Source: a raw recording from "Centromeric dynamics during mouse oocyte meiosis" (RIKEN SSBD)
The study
The collection holds confocal time-lapses of mouse oocytes in meiosis, made to follow SUMO, PIAS ligases, Sgo2 and PP2A at centromeres, and centromeric cohesion.

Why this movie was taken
It is one of a set of oocytes expressing tagged SUMO2, SUMO3 or, probably, UBC9 (the SUMO-conjugating enzyme). Going by the folder name, this oocyte expresses SUMO3 in its conjugatable (gg) form; a non-conjugatable (ga) form was filmed too. Green is the tagged SUMO; magenta is not named for this set and is probably H2B-mCherry (chromosomes). No drug or other treatment is stated. Each frame is a maximum projection of 10 planes 2.7 µm apart, so depth is lost. 112 frames, about 6.62 min apart, 0 to 734.3 min; 0.085 µm per pixel, 30 µm field. The meiotic stage at the first frame is not recorded. This is one of two recordings in the session, probably consecutive parts. Whole-field jumps are probably microscope re-centring. Images are smoothed, gamma 0.8, with one fixed contrast per channel, so a weak channel can show mostly background; bleaching is uncorrected. Two frames are missing and black. Nobody chose this recording for what it shows, so it may be uneventful.

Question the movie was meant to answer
Where is tagged, conjugatable SUMO3 found relative to the chromosomes during oocyte meiosis, and does this change over time?

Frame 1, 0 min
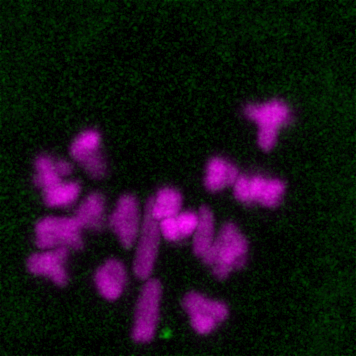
This is a mouse oocyte in meiosis, and its chromosomes, probably marked by H2B-mCherry, are condensed into about 16 to 20 separable, stubby bodies. Their rod, cross and three-lobed shapes fit bivalents: paired homologues held by crossovers and by cohesin along the arms. They are scattered rather than lined up on a plate, so the oocyte is most likely in prometaphase I, after nuclear envelope breakdown, with a spindle (unlabelled here) still capturing and aligning them. Overlap in the projection prevents a firm count of the 20 expected.

In other work, separase cleaves arm cohesin at anaphase I, while Sgo2 and PP2A protect centromeric cohesin so that sister chromatids stay joined until meiosis II. SUMO is attached to target proteins by UBC9, often helped by PIAS ligases, and can change their binding or location. Conjugatable SUMO3 can join these targets, so the movie asks whether it gathers at centromeres or elsewhere, and when.

For now tagged SUMO3 is faint and diffuse, with no clear enrichment on the chromosomes. One compact focus lies beside a rod-shaped bivalent but off its chromatin; it could be a SUMO-rich body or a tag aggregate. Weak centromeric pools may be hidden beneath the bright chromatin signal.

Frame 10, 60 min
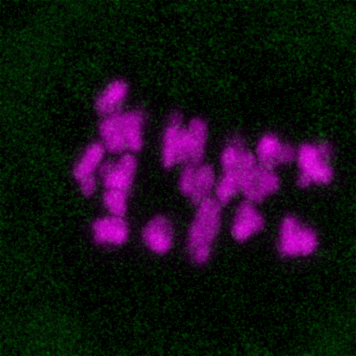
The bivalents are congressing: over the hour the set narrows from about 21 to 16 µm along one axis while staying about 22 µm wide, making a looser version of a plate. The outlying bivalents on one side draw in gradually, and the long rod on the opposite side joins the group by about 53 min. Individual bivalents turn and regroup as they move. Spindle microtubules and kinesin motors probably drive this. Homologues have not separated, so arm cohesion still holds, and this supports prometaphase I.

Tagged SUMO3 still shows no enrichment on chromosomes. The compact focus is about 1 µm from chromatin at first but 5 µm away at 26 min, and it is not seen from 33 min, so it was probably not attached to that bivalent; it may have left the imaged depth or dispersed. The diffuse signal is slightly weaker around the chromosomes than farther out, perhaps because the spindle region holds less of the tag, or less autofluorescent cytoplasm.

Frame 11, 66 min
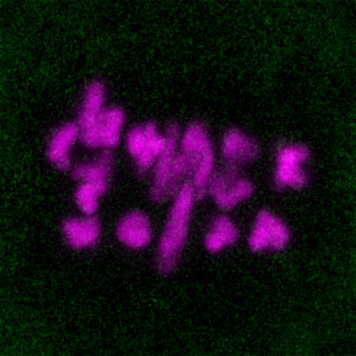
The bivalents are still in prometaphase I, being repositioned and turned by the spindle without tightening further: the set stays about 22 by 16 µm. Most bivalents shift together by 2 to 2.5 µm, so that part is probably drift of the spindle or oocyte, or stage movement. Local rearrangement is clearest in the middle, where the bivalents separate into a compact, brighter body and fainter elongated ones lying roughly parallel to the long rod. The rod itself looks thinner and longer, about 7.5 µm against 5.5 to 6 µm.

Opposing pull on homologous kinetochores could stretch bivalents like this, with crossovers and arm cohesin resisting, but tilting into the projection plane or separation from an overlapping neighbour would look similar. Without labelled kinetochores, biorientation cannot be confirmed. No homologue pair has clearly come apart.

Tagged SUMO3 remains faint and diffuse, weaker around the chromosomes, with no resolved centromeric focus, so this movement occurs without detectable SUMO3 recruitment.

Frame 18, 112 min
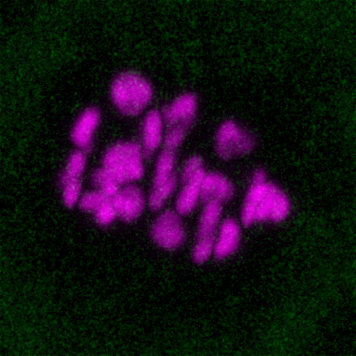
The bivalents are turning to share one axis, probably as the spindle becomes better organised and homologous kinetochores are pulled toward opposite poles. By 79 min many central bivalents have become narrow, roughly parallel rods, and the arrangement persists to 112 min while the group tilts as a whole. This fits growing biorientation, with the spindle axis probably along the rods, but kinetochores and poles are unseen. Several bodies stay round or broad; they may be bivalents viewed from another angle, or not yet aligned.

The outlying cross-shaped bivalent closes on its three-lobed neighbour by 93 min, helping to shorten the set from about 22 to 19.5 µm. The bivalents remain staggered along the presumed spindle axis, so there is no tight metaphase plate, and no homologues visibly separate.

The 7.5 µm rod seen at 66 min gives way to shorter, overlapping rods, so overlap now explains it better than stretching.

Tagged SUMO3 remains diffuse and lower around the chromosomes, so this alignment brings no detectable chromosomal enrichment.

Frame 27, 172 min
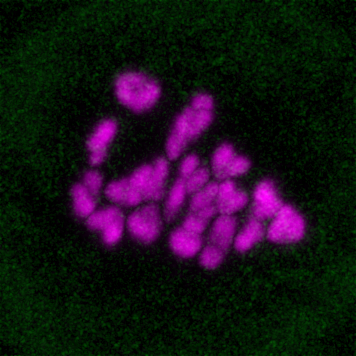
The oocyte is still in prometaphase I: the spindle keeps moving individual bivalents, with no tight plate resolved in this projection, and the set stays about 20 by 17 µm. The faint outlier above the centre joins its neighbours by 146 min. One round bivalent on the opposite edge appears to swing outward by 146 min and return level with its lobed neighbour by 159 min. This back-and-forth fits unequal, changing pulls on its two kinetochores, probably while attachments are still being corrected, although overlap makes its identity uncertain. The farthest round bivalent remains outside the group; its dimmer centre at 172 min could reflect a ring bivalent or an end-on view.

The shared rod orientation has partly persisted, with several bivalents again showing lobed or oblique profiles, so biorientation is probably incomplete. The cross-shaped and three-lobed neighbours resolve as separate bodies again; they had only overlapped. No homologues visibly separate.

Tagged SUMO3 remains diffuse and lower in a broad zone around the chromosomes, without chromosomal foci.

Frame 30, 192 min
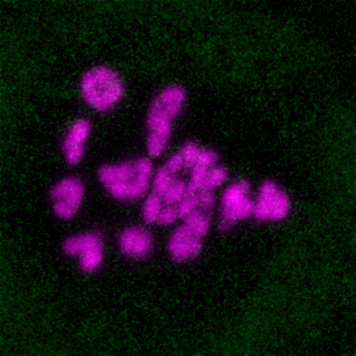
The spindle is still rearranging bivalents, with no tight metaphase plate resolved in this projection. Central bivalents crowd together as several on one flank spread apart: by 185 min, gaps of roughly 1 to 2 µm open between the oval, lobed and round bodies that were touching or nearly so, while the whole set stays about 20 by 18 µm. Uneven pulling and pushing by microtubules on separate bivalents probably explains this, since drift would move them all alike.

The parallel rods at the centre persist to 185 min, then give way by 192 min to short, rounded profiles around a small chromatin-free gap. The bivalents have probably tilted or shifted in depth, so shared orientation remains unstable. The long body above them briefly resolves into two, so it is probably two overlapping bivalents rather than homologues separating.

The outlying round bivalent keeps its dimmer centre through most views, favouring a ring bivalent with two crossovers, although an end-on view remains possible. Tagged SUMO3 remains diffuse, without chromosomal foci.

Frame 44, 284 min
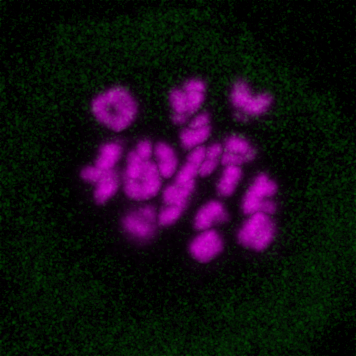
The oocyte is still in prometaphase I: its bivalents begin to form a band, then loosen again. By 205 min the central bivalents are narrow, nearly parallel rods, and by 225 min the set has shortened along the presumed spindle axis from about 18 to 14 µm. It relaxes to about 15.5 µm by 271 min while its width falls from 20 to 16.5 µm. Attachments are probably still being corrected, though spindle tilt could contribute.

One bivalent leaves the central cluster and moves about 4 µm outward by 251 min, level with the outlying ring, then shows a V shape. Microtubules probably pull it more strongly toward one pole. The ring's clear hole at 271 and 284 min strengthens the two-crossover interpretation. The long body above the centre resolves into two bivalents, confirming overlap; no homologues visibly separate.

Tagged SUMO3 remains diffuse and reduced around the chromosomes, without foci, so neither alignment nor its loss brings detectable recruitment.

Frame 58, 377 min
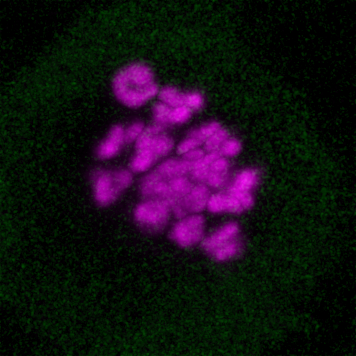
The spindle is gathering bivalents toward its middle, but the oocyte is still in prometaphase I, without a clear plate. From 318 min the central bivalents crowd together, and by 377 min many overlap in one mass with few gaps. The V-shaped outlier steadily closes on its neighbour, from about 5 µm away to contact or overlap at 377 min, so its outward excursion was reversible. Renewed congression probably explains this, but the spindle may also be tilting so that bivalents overlap in depth.

The ring bivalent drops level with the flank at 318 min, then returns to the edge, and its hole persists; it is the clearest bivalent still outside. Rods that ran roughly parallel at 344 min become harder to resolve. Because depth is lost, an obliquely viewed plate could look scattered, so a plate cannot be excluded here.

No homologues visibly separate. Tagged SUMO3 still forms no chromosomal foci, so this crowding brings no detectable recruitment, but the diffuse signal close to the bivalents rises toward the level farther out. The depleted zone is therefore becoming less marked, perhaps because the spindle is changing or moving within the imaged depth.

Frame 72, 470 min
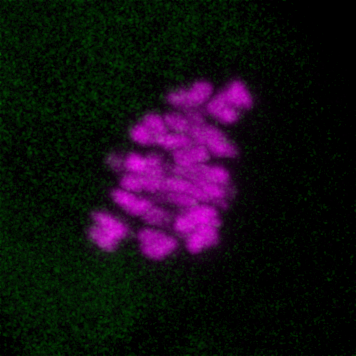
The spindle has aligned most bivalents into a metaphase-I-like plate, now that its changing orientation shows them more nearly edge-on. From 390 to 437 min the bivalents become narrow parallel rods and their common axis swings steadily, continuing to 470 min for a total of roughly 60°. The spindle or the whole oocyte is therefore probably turning. At 437 min the plate is about 18 µm long and only 9 µm thick. It appears broader and looser by 470 min, with rounded bivalents apart at one end; renewed tilt or some loss of alignment could explain this. Some of the earlier gathering and loosening was therefore probably changing view.

The ring bivalent's hole closes by 423 min as it probably turns edge-on. Rods still span the plate, so arm cohesion has not visibly released.

Tagged SUMO3 forms no clear chromosomal foci, though its diffuse distribution changes. By 437 min the depleted zone is no longer detectable on the side of the plate facing the oocyte interior, where the signal is as high beside the bivalents as farther out. On the other side it falls away, possibly because the spindle is nearing the cortex, though no membrane is marked. The spindle may have shrunk, or moved so that more cytoplasm lies above or below it.

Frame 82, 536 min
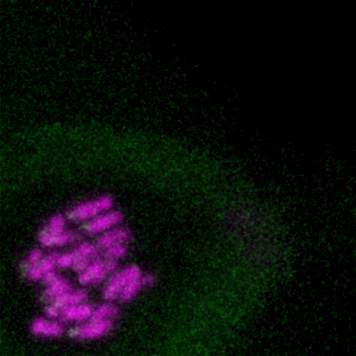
The oocyte passes from metaphase I into anaphase I at about 529 min: separase has probably cleaved arm cohesin, releasing homologues to move to opposite poles. Before this the plate swings back by roughly 50°, and until 523 min bivalents still span it, with ends piling into an arc on the side facing the cell edge. At 529 min the set suddenly lengthens along the rod axis from about 11 to 17 µm and becomes many short rods with a paler middle, probably two groups of dyads starting to part, though a tilt may add to this. By 536 min the main set contains parallel rods of about 4 by 1.5 µm. A very faint chromatin patch lies about 14 µm away near the cell edge, probably the partner set out of focus, heading for the future polar body. No polar body is resolved, and the main set's displacement may include a field shift.

Tagged SUMO3 joins the chromosomes before they separate: a few weak foci lie on bivalents from about 483 to 503 min. At 529 min the signal is higher toward both outer ends of the set, and at 536 min it is brighter on rod ends facing away from the partner patch. Mouse centromeres are near-terminal and lead in anaphase, so this is probably centromeric SUMO3. Diffuse SUMO3 surrounds a darker zone at 536 min, probably the anaphase spindle.

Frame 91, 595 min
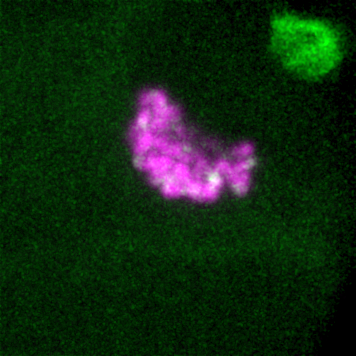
The oocyte appears to complete anaphase I and pass through telophase I. At 542 min the retained dyads still lie parallel, with arms trailing toward the cell edge. By 556 min they overlap, and by 569 min they form a compact, brighter crescent about 11 µm long, probably as microtubules draw centromeres together near a pole. The darker zone around them fills with diffuse SUMO3, which fits spindle breakdown or remodelling. From 576 min the mass loosens, showing a hole at 582 min and a protruding chromatin group by 595 min. It does not return to an interphase nucleus; other work in mouse oocytes describes about 40 min from anaphase onset to a brief interkinesis with partial decondensation (PMC6680117), which fits this timing but is not resolved here.

Tagged SUMO3 now marks chromosomes more clearly, first along the leading side, then as several speckles and one brighter focus from 576 min. Clustered centromeres are a likely site, but crowding in projection may exaggerate this.

A SUMO3-rich structure first enters the edge of the view at 556 min, on the side toward the cell edge, and by 595 min is seen whole as a body about 7 by 5 µm with no clear chromatin. It lies on the side where the partner set was heading, so it could be a midzone or midbody remnant, or part of the polar body. Polar body extrusion itself is not seen.

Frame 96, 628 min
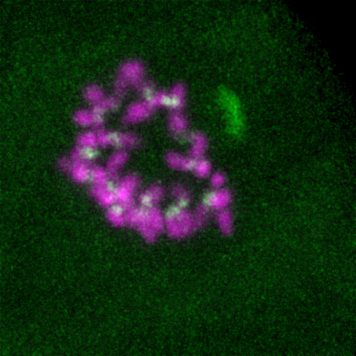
The oocyte has probably entered prometaphase II. The crowded dyads fan out into a ring about 15 µm across, gradually until 615 min, then faster as a chromatin-free centre opens. Microtubules of a forming meiosis II spindle probably push the dyads outward. The ring resembles the prometaphase belt of mouse meiosis I, but tracking of mouse oocytes found no such belt in prometaphase II (PMC6680117), so this may be a passing arrangement or a matter of view. Many dyads now show two lobes, and sister chromatids remain visibly joined.

Tagged SUMO3 resolves into discrete foci on many dyads, several of them paired and lying where two lobes meet. This fits sister centromeres, where protected cohesin would persist, though no centromere marker confirms it. Because the foci remain as the dyads spread, crowding alone cannot explain the enrichment.

The SUMO3-rich body becomes a bright-rimmed cup at 609 min and a thin arc by 615 min; it is absent at 622 min and faint at 628 min. This fits a curved disc turning edge-on and moving in depth, probably a midbody or midzone remnant.

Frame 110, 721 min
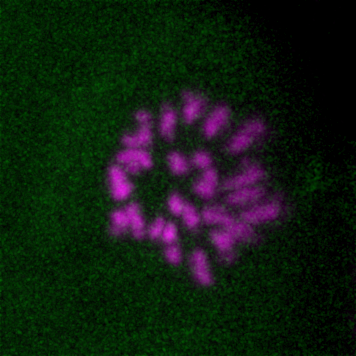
The oocyte is organising its dyads on a meiosis II spindle, while SUMO3 leaves their probable centromeres. The dyads spread to about 19 µm at 642 min, scatter unevenly by 662 min, then gather by 708 min into a rosette about 15 to 17 µm across, with many arms pointing outward. Chromosomes travelling up to 15 µm from the centre are known from prometaphase II in mouse oocytes (PMC6680117). This fits late prometaphase II or a metaphase II plate seen obliquely or end-on; sister chromatids have not visibly separated.

SUMO3 foci are clear to 642 min, weaken from 648 min, are few and faint by 675 min, and leave at most one or two specks by 708 min. Deconjugation or turnover may explain this. Part of the drop at 655 to 662 min coincides with a change in the imaged region, but the foci do not return when the surrounding signal recovers by 708 min and dyads are sharp.

The SUMO3-rich disc, about 6 to 7 µm long, is back from 655 min and brightens. It lies between the oocyte and a broad, blurred chromatin mass, faint at 648 min, clear from 655 to 695 min and leaving the view by 701 min. The mass is probably first polar body chromatin, which supports completed meiosis I and a midbody or midzone remnant. The disc is gone at 721 min, too abruptly to tell disassembly from movement out of focus.

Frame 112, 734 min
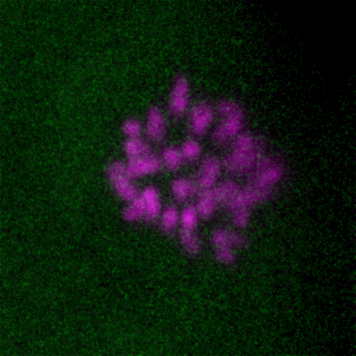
The oocyte still holds its dyads in a meiosis II rosette, with no sign of anaphase II, while the spindle keeps repositioning them. The rosette stays about 15 to 16 µm across, but its chromatin-free centre narrows from roughly 3 to 4 µm to a slit as dyads on the side away from the cell edge shift inward. Those facing the edge blur into one another. Microtubules probably drive some of this, although tilt or a focus change could contribute. One outlying dyad changes from a rod to an oval and then a V; it is probably turning to show splayed sister arms still joined at one end, as expected once arm cohesin is lost but centromeric cohesin remains.

Tagged SUMO3 stays diffuse, without chromosomal foci, and its disc is no longer seen. In this oocyte, detectable chromosomal SUMO3 was therefore transient, from late metaphase I, about 45 min before anaphase, into prometaphase II. Mouse oocytes normally arrest at metaphase II, but the movie ends too early to show a stable arrest.

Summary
In meiosis I, the spindle aligns bivalents, homologues held by crossovers and arm cohesin, and then separates them. In this oocyte, scattered bivalents repeatedly gathered, turned and loosened from 0 to about 377 min, consistent with attachments still being corrected, though spindle tilt contributed to the changing view. A metaphase-I-like plate was clearest at 437 min. Homologues probably began to separate between 523 and 529 min, presumably after separase cleaved arm cohesin. The retained dyads compacted by 569 min, loosened, and spread into a ring by 628 min, probably on a forming meiosis II spindle. They ended as a rosette at 734 min, with no visible sister separation, as expected if centromeric cohesin remained protected. Tagged SUMO3 was diffuse and low around the bivalents at first, formed weak foci on still-aligned bivalents from about 483 min, grew stronger through anaphase I, resolved into discrete foci by 628 min, and was almost gone by 708 min. A SUMO3-rich disc, seen from 556 min, lay between the oocyte and probable polar body chromatin at 655–695 min.

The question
Partly answered. Tagged SUMO3 changes location: no clear chromosomal foci are detected from 0 to 470 min (frames 0, 112, 377), weak foci appear on bivalents at about 483–503 min, signal is higher toward both outer ends of the separating set at 529 min, speckles are clear at 576–595 min, discrete and often paired foci sit on dyads at 628–642 min, few remain by 675 min, and none is detected at 721–734 min. A second oocyte with the same construct also shows foci on bivalents, about 70 min before its anaphase I. The foci are probably centromeric, but no centromere marker confirms this. Diffuse SUMO3 roughly doubles around the time the foci strengthen and is brighter at 734 min than at the start, so low tag level could hide early foci but hardly explains their later loss. Indeed, in fixed mouse oocytes endogenous SUMO-2/3 was reported on chromosomes from before metaphase I through metaphase II (PMC11496499). Bleaching, focus and projection remain limits. This movie contains no non-conjugatable form, so it cannot show that the enrichment requires conjugation.

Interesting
1. The SUMO3-rich disc probably marks a midzone or midbody remnant, so SUMO may modify proteins there during polar body extrusion. In a second oocyte a similar disc sits at the cleavage furrow, with a strand of lagging chromatin reaching it. I am fairly confident of its position, moderately of its identity; fixed oocytes showed no SUMO-2/3 in the anaphase I midzone (PMC11496499), so it may form later or depend on the tag. Label tubulin, Aurora B or MKLP1 and the membrane, and compare SUMO3-ga.

2. Chromosomal SUMO3 becomes detectable about 45 min before anaphase I and disappears as meiosis II dyads organise. Appearing before homologues separate argues against anaphase as the trigger; rising tag level, completed alignment or changing kinase activity might set the start. I am fairly confident of the order, but the cause is a guess. Acutely inhibit Cdk1, APC/C or SUMO E1, with a centromere marker and constant tag level.

3. Diffuse SUMO3 is reduced in a broad zone around the bivalents. This zone fades by about 437 min on the side facing the oocyte interior, a dark zone is seen again around the separating dyads at 536–549 min, and it fills by about 569 min. The spindle may exclude the tag or SUMO-rich cytoplasm, but spindle movement within the imaged depth could produce the same changes. I am fairly confident of the zone, not of its cause. Co-image tubulin and an inert GFP, and depolymerise microtubules.

